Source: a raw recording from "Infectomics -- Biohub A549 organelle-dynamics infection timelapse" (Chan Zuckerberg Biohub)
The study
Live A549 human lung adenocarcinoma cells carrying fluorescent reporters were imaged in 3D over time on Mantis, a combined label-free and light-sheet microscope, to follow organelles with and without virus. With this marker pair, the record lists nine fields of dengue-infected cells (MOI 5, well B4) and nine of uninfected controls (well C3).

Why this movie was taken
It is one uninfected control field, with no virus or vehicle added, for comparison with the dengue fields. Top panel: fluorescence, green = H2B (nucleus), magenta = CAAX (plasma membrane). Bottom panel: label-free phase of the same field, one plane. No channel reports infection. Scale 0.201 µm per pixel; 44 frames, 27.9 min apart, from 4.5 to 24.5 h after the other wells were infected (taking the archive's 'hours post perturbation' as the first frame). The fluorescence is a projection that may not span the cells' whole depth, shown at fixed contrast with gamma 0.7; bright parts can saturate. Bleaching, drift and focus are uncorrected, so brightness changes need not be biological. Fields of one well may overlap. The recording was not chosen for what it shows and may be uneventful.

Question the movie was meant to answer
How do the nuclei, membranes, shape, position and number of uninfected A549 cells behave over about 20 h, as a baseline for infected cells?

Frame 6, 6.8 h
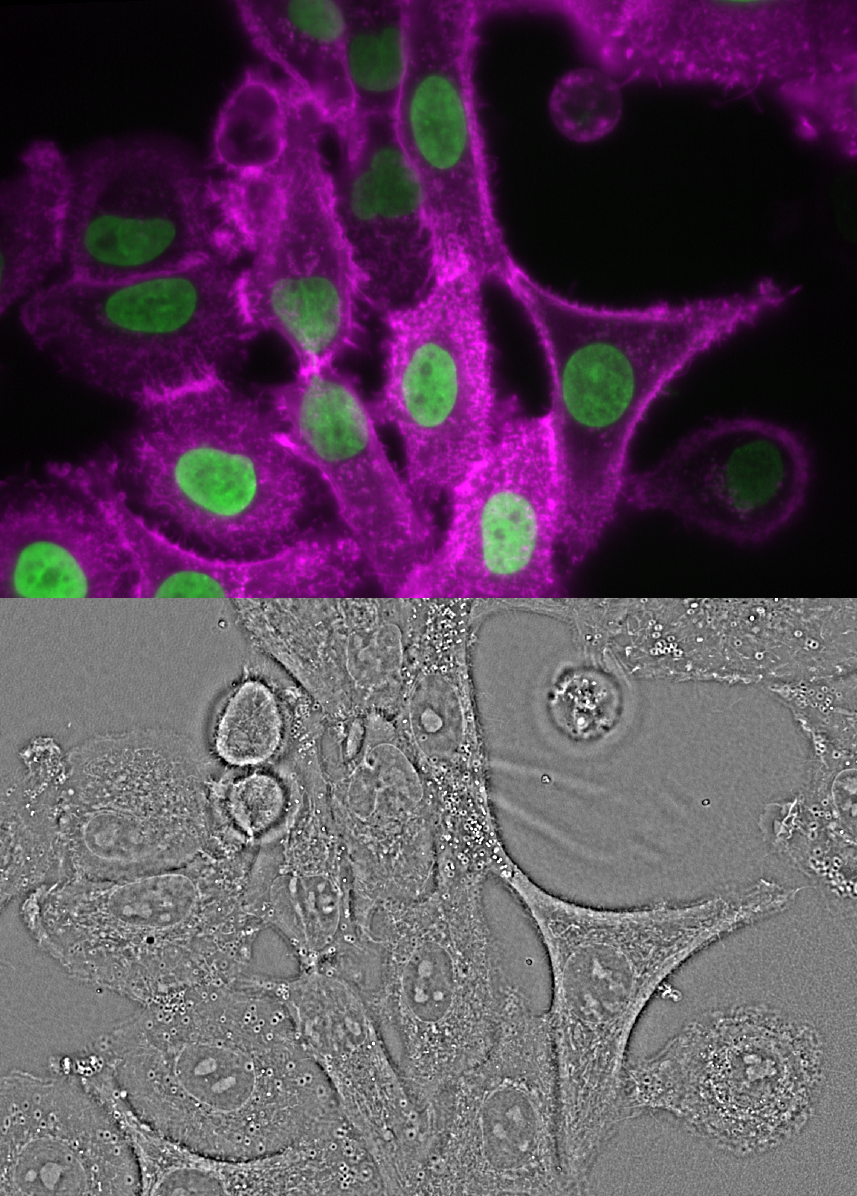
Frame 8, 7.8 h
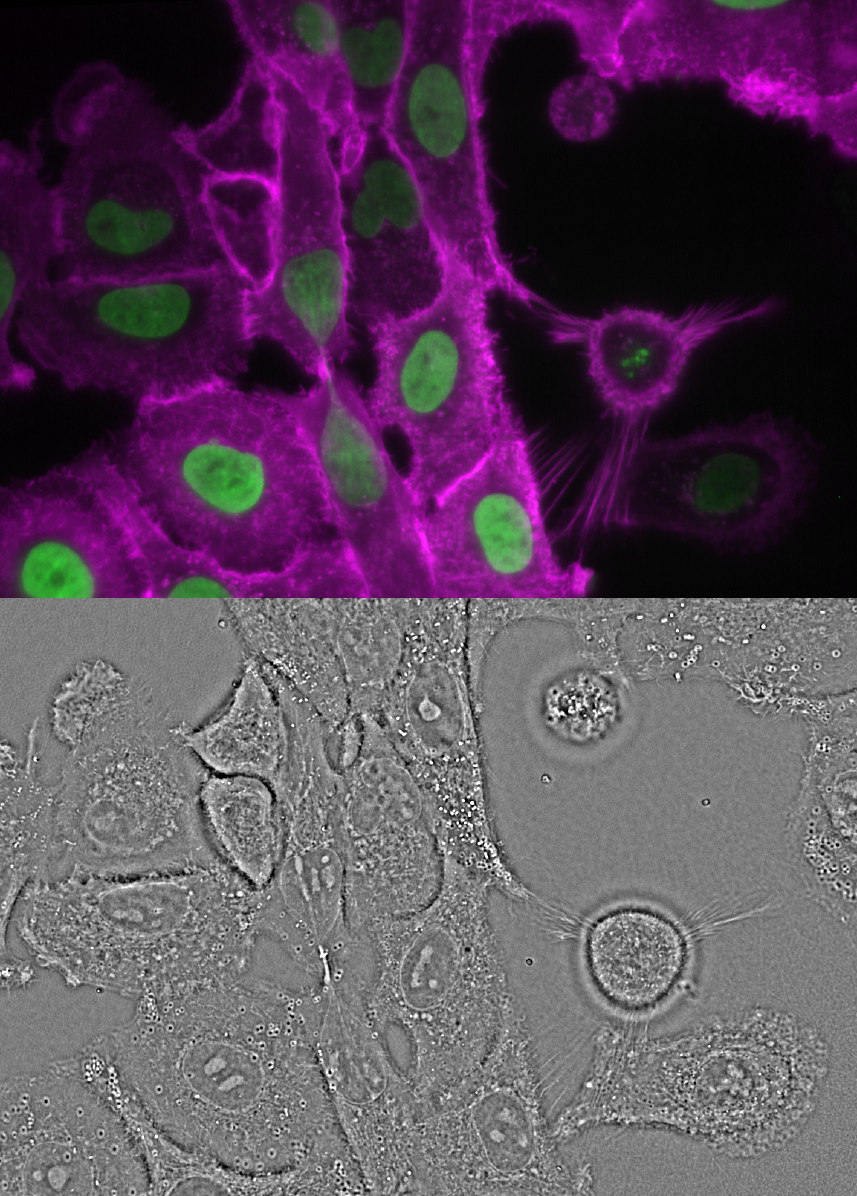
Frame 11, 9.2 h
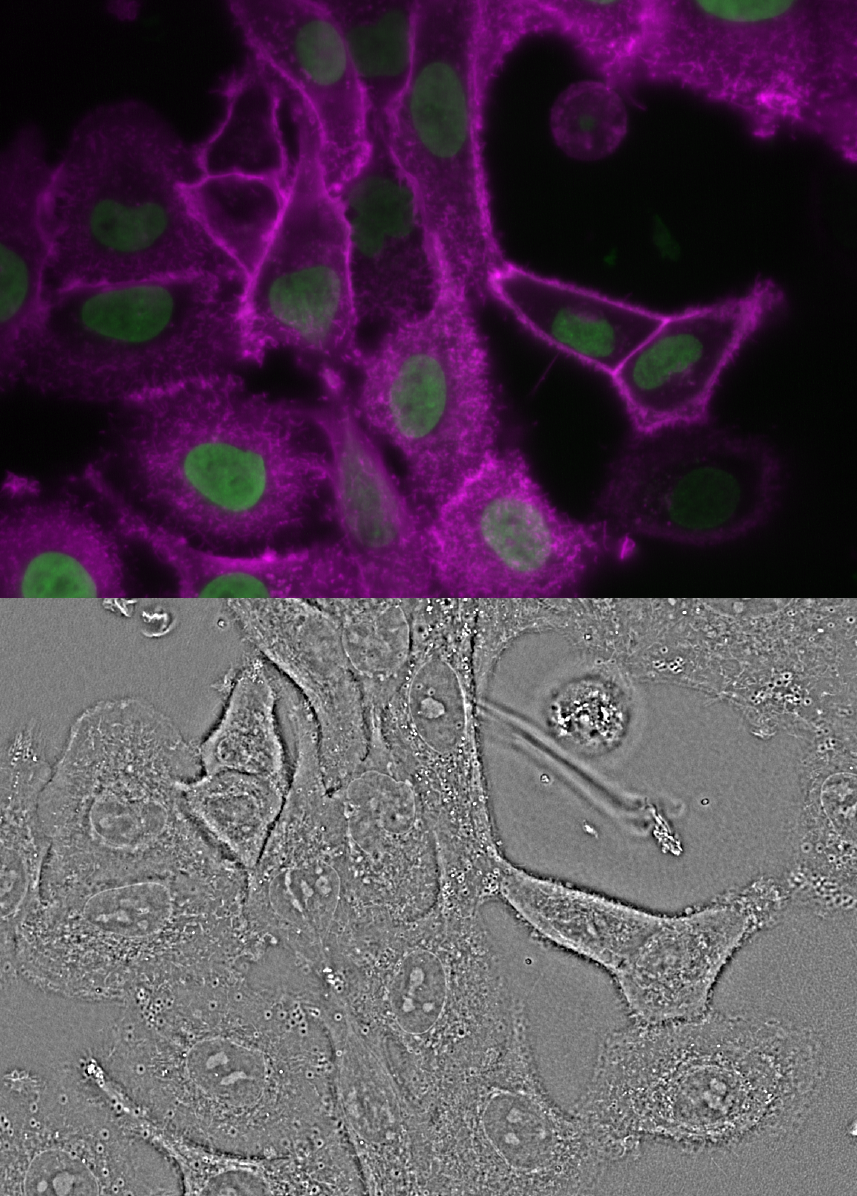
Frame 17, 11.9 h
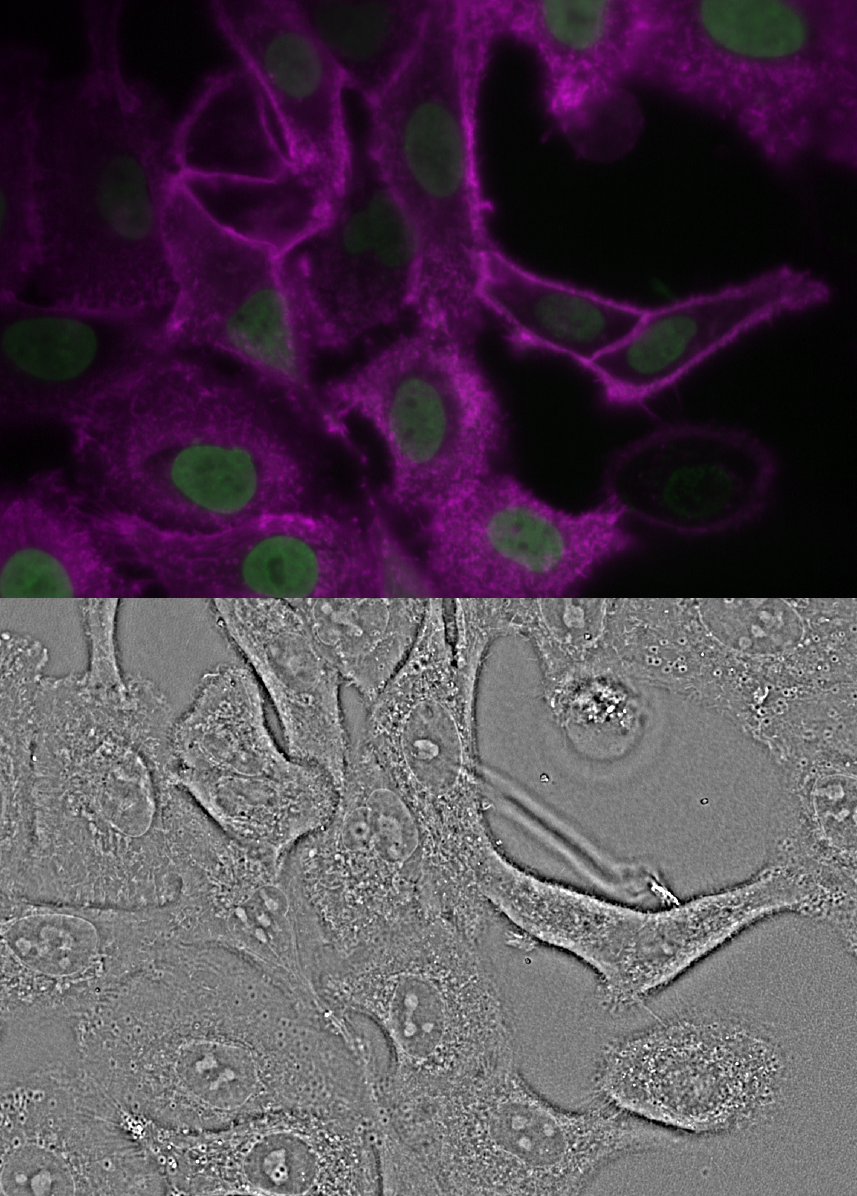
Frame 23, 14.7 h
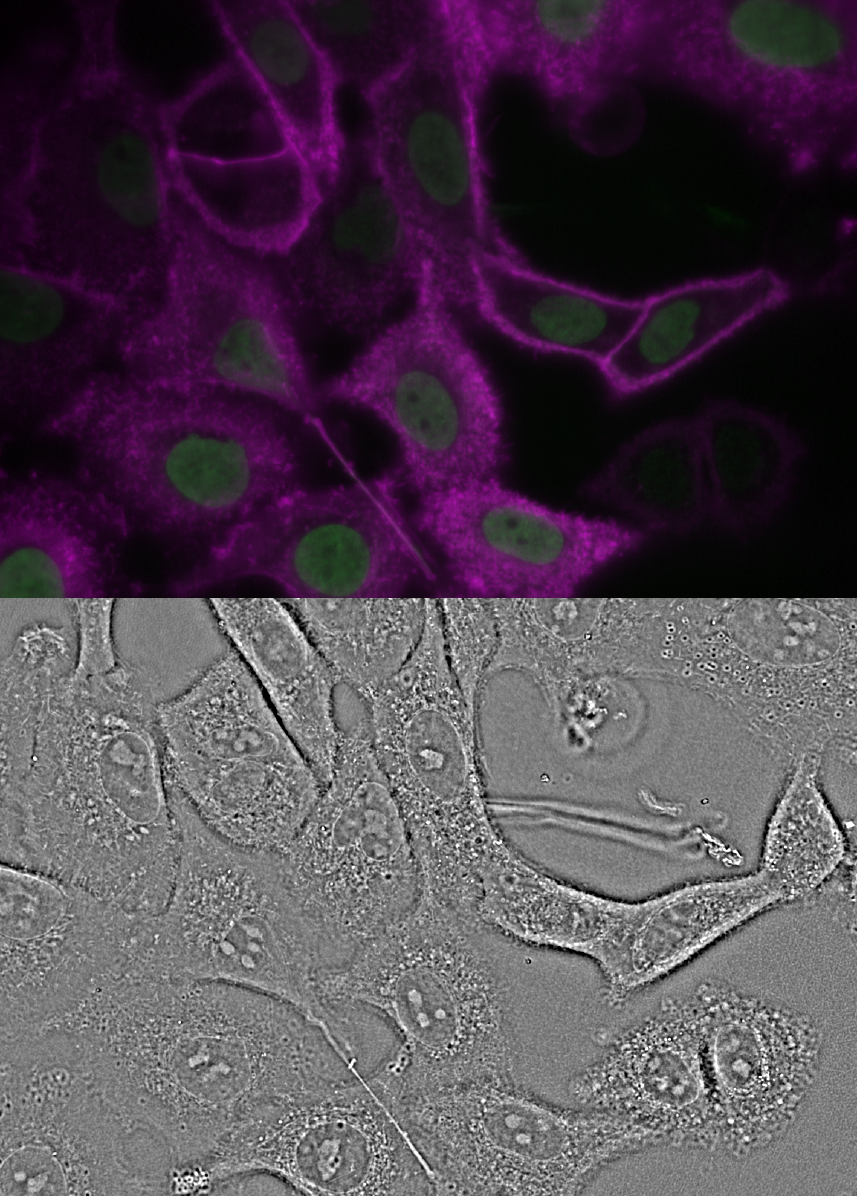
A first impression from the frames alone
Probable chromatin bridge lasting about 16 h in an unperturbed cell, stretched into a long tether that slackens and tightens. Frames: the two reforming nuclei are drawn into points and joined by a thin H2B thread by about 7 h. From about 13 h the connection is a straight CAAX strand tens of micrometres long with a phase-dense bead. It kinks near 18.5 h and is straight again at about 22-23 h. The upper nucleus stays triangular, with its point toward the strand, for most of the movie. Known: bridges that escape early resolution can delay abscission, and bridge breakage can start genome rearrangement. Inference: the bridge survives repeated changes in traction without an obvious snap, so it may be unusually extensible or be fed by chromatin drawn from the nucleus. In several frames (about 16-22 h) CAAX shows only a segment with abrupt ends, so continuity with the upper cell is not proven. The strand could instead be a retraction fibre or midbody remnant with weak spectral bleed-through.

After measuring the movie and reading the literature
One division leaves sister nuclei tethered for hours
After one of three divisions examined in an uninfected lung-cancer cell culture, the two daughter nuclei stayed joined by a thin thread carrying the DNA-packaging protein H2B, which stretched to about 40 micrometres and was still detectable on and off until almost 18 hours after the chromosomes separated.

What could not be tested comes first. There is no DNA, nuclear-envelope or midbody marker, no 3D stack, and the lower nucleus is out of view from about 13.3 h. A DNA thread, an uncut canal and a tether intact to the end are therefore inferences, from one event.

When a cell divides, its chromosomes should part completely. In 1 of 3 divisions examined closely here, they seem not to. Anaphase is at 5.4 h; from 6.8 h the daughter nuclei are pointed towards each other and joined by a thin H2B thread. The gap grows from 4 to about 40 um by 11.5-12.9 h, with the last values rough. The other two divisions give rounded nuclei without a thread, though their daughters stay adjacent.

The main worry was membrane colour leaking into the H2B channel. Mid-thread H2B:CAAX contrast is at least 0.3 in 5 of 6 frames measured, but only 0.07 at 12.4 h. Later, the strand exceeds the largest of 142-271 membrane patches per frame in 13 of 18 frames, exceeds only their 95th percentile in 3 (22.2-23.1 h), and falls within them in 2 (18.4-18.9 h). I picked strand ends mostly on H2B images, which favours a high ratio; the controls are mixed membrane, not isolated fibres.

Phase shows a longer strand than CAAX, with a bright bead that is probably a midbody. The best reading is a chromatin bridge inside a long intercellular bridge. H2B can occupy such bridges without DNA (PMC6912571); that remains open for the late strand but does not explain nuclei drawn to points.

Unbroken survival is not shown. H2B falls at 18.4-19.8 h as the strand bends and returns at 20.3-20.8 h. It is not seen after 23.1 h, when the bead vanishes. Loss of depth, breakage and redistribution cannot be separated.

Could the processing produce it? A projection can overlay objects at different depths and hide parts of a thread, so the gaps and fades may be its work. It is unlikely to make a thread that stays joined to two separating nuclei from 6.8 to 8.7 h. Gamma and clipping affect ratios; controls in the same frames share this only in part.

Nearest opened paper: PMC7347108 already describes interphase bridges with a median lifetime near 10 h that reach hundreds of um. Unusual extensibility is untested. No similar thread appears in 5 other movies at 12 sampled frames each. What is left is one spontaneous A549 example in a control field.

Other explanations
1) CAAX-rich fibre with bleed-through: about 5% for the early thread, 10% for the late strand. Against: 5 of 6 mid-thread frames and 13 of 18 late frames have far more H2B than membrane gives. For: frames 18, 31-34, 43.
2) DNA-free H2B at the intercellular bridge (PMC6912571): about 5% early, 20% late. For: H2B is the only nuclear label, and the late H2B flanks a midbody-like bead. Against: it should not draw both nuclei to points. The 2 comparison divisions lack an H2B thread, but their daughters stay adjacent with no long bridge, so they test this weakly.
3) Chromatin broke earlier and a tail remains in a persistent tube: about 20%, most likely at 18.4-19.8 h or after 23.1 h. For: H2B falls in 31-34 while CAAX contrast stays at 67-94. Against: H2B returns in 35-36 and the upper nucleus stays pointed. The lower end is unseen.
4) The fading itself: leaving the imaged depth is the simplest reason (about 65%); the thread also fades in frames 14-16. Real redistribution of chromatin on slackening is the alternative.
5) Post-abscission midbody remnant: not excluded late, since abscission was not measured; it does not explain the early thread.

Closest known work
NEAREST, opened by keyword passages: PMC7347108. Chromosome bridges persist into interphase with a median lifetime of about 10 h, reach hundreds of um, show taut and slack parts before breaking, and in RPE-1 held below about 50 um almost never broke. Same: long-lived interphase bridge, stretched as cells move apart, taut and bent states. Differs: induced bridges, GFP-BAF, many cells. Left as new: only one spontaneous example in A549 with H2B, CAAX and phase together.
PMC12528419 (opened by passages): nuclei joined by bridges are stretched along them; stretched and loose bridges; LINC-dependent tension.
PMC6912571 (opened by passages): DNA-independent H2B at the intercellular bridge; control HeLa half severed by 130 min; H2B-depleted cells have overextended bridges, several lasting over 4 h.
PMC8160109 (opened by passages): review of bridge fates and the abscission checkpoint.
PMC8505897 (opened by passages): spontaneous U2OS bridges filmed for 30-60 min; its abstract says bridges break in mitosis or last to the next interphase.
Not opened, abstracts only: PMC4855533, PMC8699595, PMC3411112, on chromatin delaying abscission.

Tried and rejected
Lower-nucleus track after frame 19 jumped to a neighbour: discarded. Strand windows that ran off the image gave no value (frames 21, 27, 42, 44); a check covers 21 and 27, nothing covers 42 and 44. Unusual extensibility: not supported; visible length is about 40 um, a lower bound once the lower end leaves the field, so total length is unknown. Chromatin fed from the nucleus: not testable; upper-nucleus area stays 134-168 um2 to frame 43 without a clear trend. Nuclear tapering by eccentricity or solidity: no trend, so it rests on the pictures. Other control fields viewed for an overlap with the lower nucleus: none recognised by eye. Corrected on checking: 'more than 40 um' is now 'about 40'; H2B 'where magenta is nearly absent' is now low CAAX contrast in 2 of 6 frames; the claim that the bridge is shorter than published breaking lengths is withdrawn.

